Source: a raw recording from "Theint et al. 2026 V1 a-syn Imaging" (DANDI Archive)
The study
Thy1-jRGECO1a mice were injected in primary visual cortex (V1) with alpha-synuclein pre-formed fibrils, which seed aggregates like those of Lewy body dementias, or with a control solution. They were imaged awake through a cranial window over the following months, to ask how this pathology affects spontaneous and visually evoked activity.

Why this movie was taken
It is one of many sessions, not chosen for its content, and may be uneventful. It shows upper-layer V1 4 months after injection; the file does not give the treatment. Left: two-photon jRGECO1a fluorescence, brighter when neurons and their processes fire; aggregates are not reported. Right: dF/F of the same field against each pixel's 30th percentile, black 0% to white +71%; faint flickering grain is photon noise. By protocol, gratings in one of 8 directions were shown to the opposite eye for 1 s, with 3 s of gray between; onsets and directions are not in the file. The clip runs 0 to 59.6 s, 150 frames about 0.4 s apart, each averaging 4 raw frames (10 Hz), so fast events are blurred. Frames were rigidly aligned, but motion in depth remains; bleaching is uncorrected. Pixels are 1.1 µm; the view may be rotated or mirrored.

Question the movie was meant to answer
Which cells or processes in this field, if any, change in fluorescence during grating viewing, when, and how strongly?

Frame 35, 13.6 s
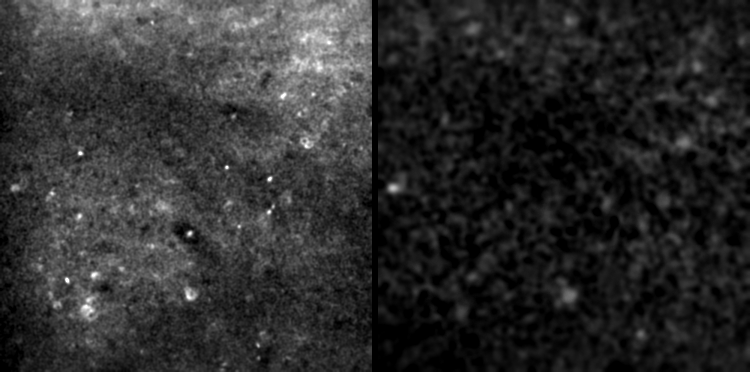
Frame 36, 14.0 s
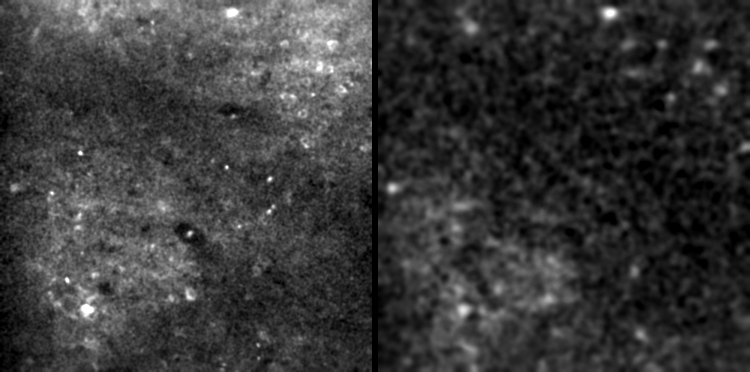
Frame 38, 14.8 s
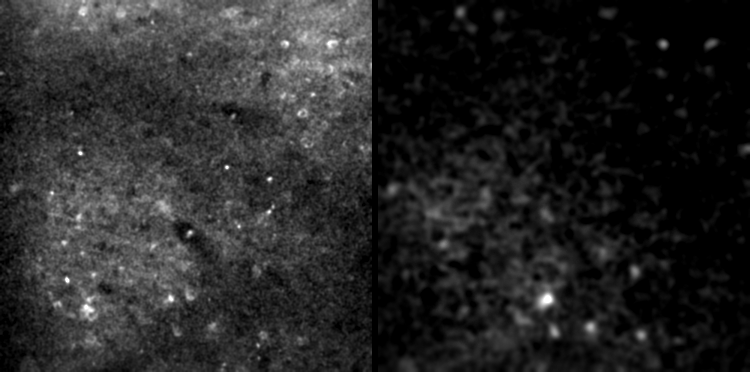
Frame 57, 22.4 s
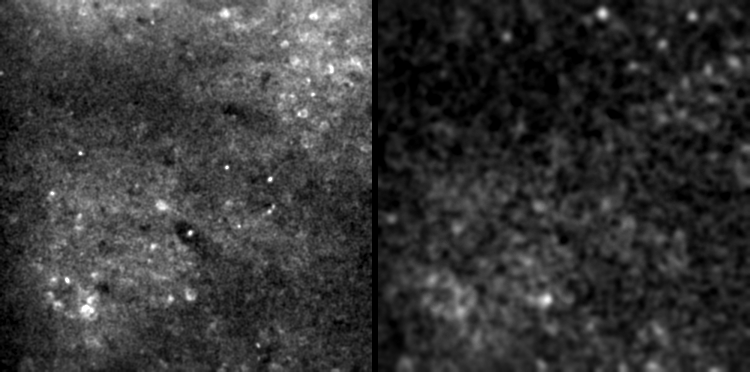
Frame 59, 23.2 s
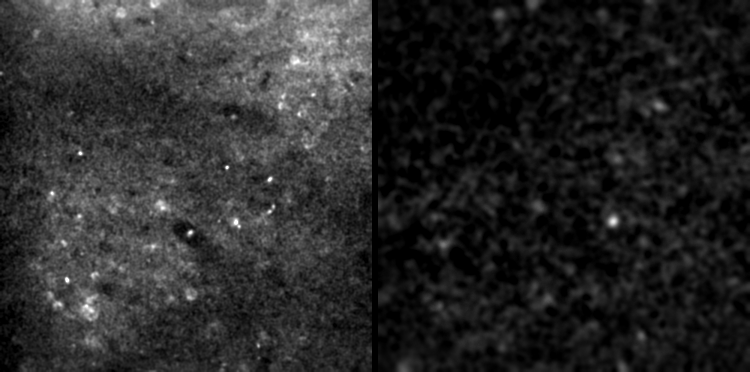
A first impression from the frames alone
Activity seems to repeat after 32 s, as if the 8 gratings ran in a fixed order. Seen: the same participants seem to return 32 s later, which is 8 cycles of 4 s. The top-edge spots lit at 10.0 s look like nearly the same set at 42.4 s. One top-edge soma seems to light at 10/42, 14/46 and 22/54 s. The cluster neuron fires at 6 and 10 s, again at 38 and 42 s, and at 18 s strongly then 50 s modestly. The compact body lights at 14.8 and 46.0 s, and at 22.4 and 54.4 s. Neuropil sizes in the notes also keep nearly the same order across the pairs 2/34, 6/38, 10/42, 14/46, 18/50, 22/54 and 26/58 s: 2, 14 and 22 s stay the largest, 18 s is intermediate, 6 and 10 s are small, and 26 s is the smallest. Known from the protocol: 8 directions at 4 s each take 32 s. Inference: a fixed direction order would turn differences between cycles into direction tuning and would strengthen the case for visual drive. The notes see the 4 s beat but not this longer repeat. Spot matches are by eye, and there are only seven pairs.

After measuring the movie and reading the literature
Same neurons fire again every 32 seconds
In this mouse's visual cortex the same sets of cells light up again 32 seconds later, as expected if the eight moving-stripe directions were shown in one fixed repeating order, although the size of the diffuse background glow does not repeat.

Neurons in mouse V1 respond selectively to the direction or orientation of a drifting grating. If eight directions run in one fixed order at 4 s each, the same neurons should return every 32 s; if order is reshuffled, they should not. There is no stimulus log, so the cells must tell us.

Two results went against the first reader. Neuropil size does not keep its order across pairs (cell-masked r=-0.29); only its spatial pattern repeats weakly. And mouse 969 shows no 32 s repeat, although mouse-13 cells matched in number and activity would have shown it in every draw.

The cells of this movie do repeat. Similarity among 132 bodies peaks at exactly 32.0 s. Mean correlation between response windows is 0.61 at eight cycles and at most 0.06 at any other lag; 7 of 7 pairs are positive, the partner eight cycles away is the best match in 14 of 14 tests, and none of 20,000 shuffles reaches this. Forty-six of 132 bodies individually repeat with r above 0.7. The result holds for bodies chosen in the first 30 s alone and for an unselected grid, and vanishes in the gray gap. The named cluster neuron, compact body and top-edge somata repeat as described. Copied frames are excluded, and frame averaging or scaling could not make different cells recur at this interval.

The recurrence is present in 3 of 3 grating movies of this mouse, weakly in mouse 308, and absent in one black-screen movie from another mouse. The four positive movies share similarity structure among the eight positions, and mouse 308 matches a template made from mouse 13 alone, so one order was probably reused. I do not extend this to the whole dataset.

The best explanation is ordinary: a fixed stimulus sequence read out by selective V1 cells. The recurrence is seen; that the items are directions rests on the protocol, and the direction sequence cannot be decoded. The full recording and stimulus log remain untested. The preprint could not be opened and the record gives no order. The nearest opened paper, PMC8397766, presented directions in order and found stable grating responses; all that is new is recovering this dataset's order from its cells.

The practical value is modest: trials of this mouse can be averaged at 32 s without a log. The caveat is that fixed order confounds direction with the preceding grating. Nothing here bears on synuclein, because treatment is unknown.

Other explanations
1. Randomised blocks with chance matches: <1% for this movie (14/14 best partners, 0 of 20,000 shuffles). Open for mouse 969, whose few strong pairs are off lag 8 (7-13, 3-11, 0-14, 2-5; 4 above null, one of them 3-11 at lag 8).
2. Spontaneous 32 s network rhythm: <1%. It needs the same exact period in several sessions; absent in the black-screen movie, though that control is one movie from another mouse.
3. Motion, bleaching, duplicated frames or display processing: <1%. Surround-subtracted signals, no noise correlation at lag 80, no repeat in the gray-gap window.
4. ROI selection: excluded by first-half ROIs and the unselected grid.
5. Items differ in something other than direction (position, spatial frequency): about 3%; only the protocol says otherwise.
6. Arousal or locomotion as cause of the cell repeat: about 1%. No behaviour record; but neuropil size, where a global state should show, does not follow 32 s.
7. Adaptation or history from the preceding grating contributes to the position-specific pattern: 20-30% as a contributor, not separable when order is fixed.

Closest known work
Nearest: PMC8397766 (opened): awake mouse V1 two-photon, 8 repeats of 12 grating directions 'presented in order', 2 s each with 4 s gray; grating responses stable over weeks. Same: fixed order and repeatable selective responses. Differs: order stated by authors, GCaMP6s, 12 directions, no synuclein. Left as new: only that this dataset's undocumented (in the files) order can be recovered as a 32 s repeat.
PMC6181368 (opened): Thy1-jRGECO1a line, 8-direction gratings, direction-selective V1 responses over 5 trials. Passages read do not give the order.
PMC8643497 (opened, a check, no match for grating, order or direction; abstract): cortical dysfunction in synucleinopathy mice; a different result.
PMC10849505 (not opened; abstract): sequence learning in V1, relevant to a history or expectation reading.
PMC12324519 (could not be opened): source paper.

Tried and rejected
Neuropil size as repeat marker: rejected. Whole-field brightness: no distinctive 32 s peak. Matching the same cells between the two 4-month sessions: fields did not register (xcorr 0.07), so order was compared through similarity matrices. Locking the sequence to raw frame 0: not supported. Decoding which direction is which: ambiguous. Mouse 969 against the shared-order template: p=0.17, p=0.33 with mouse 13 alone. Explaining mouse 969 by too few or too weak cells: not supported by matched subsampling.

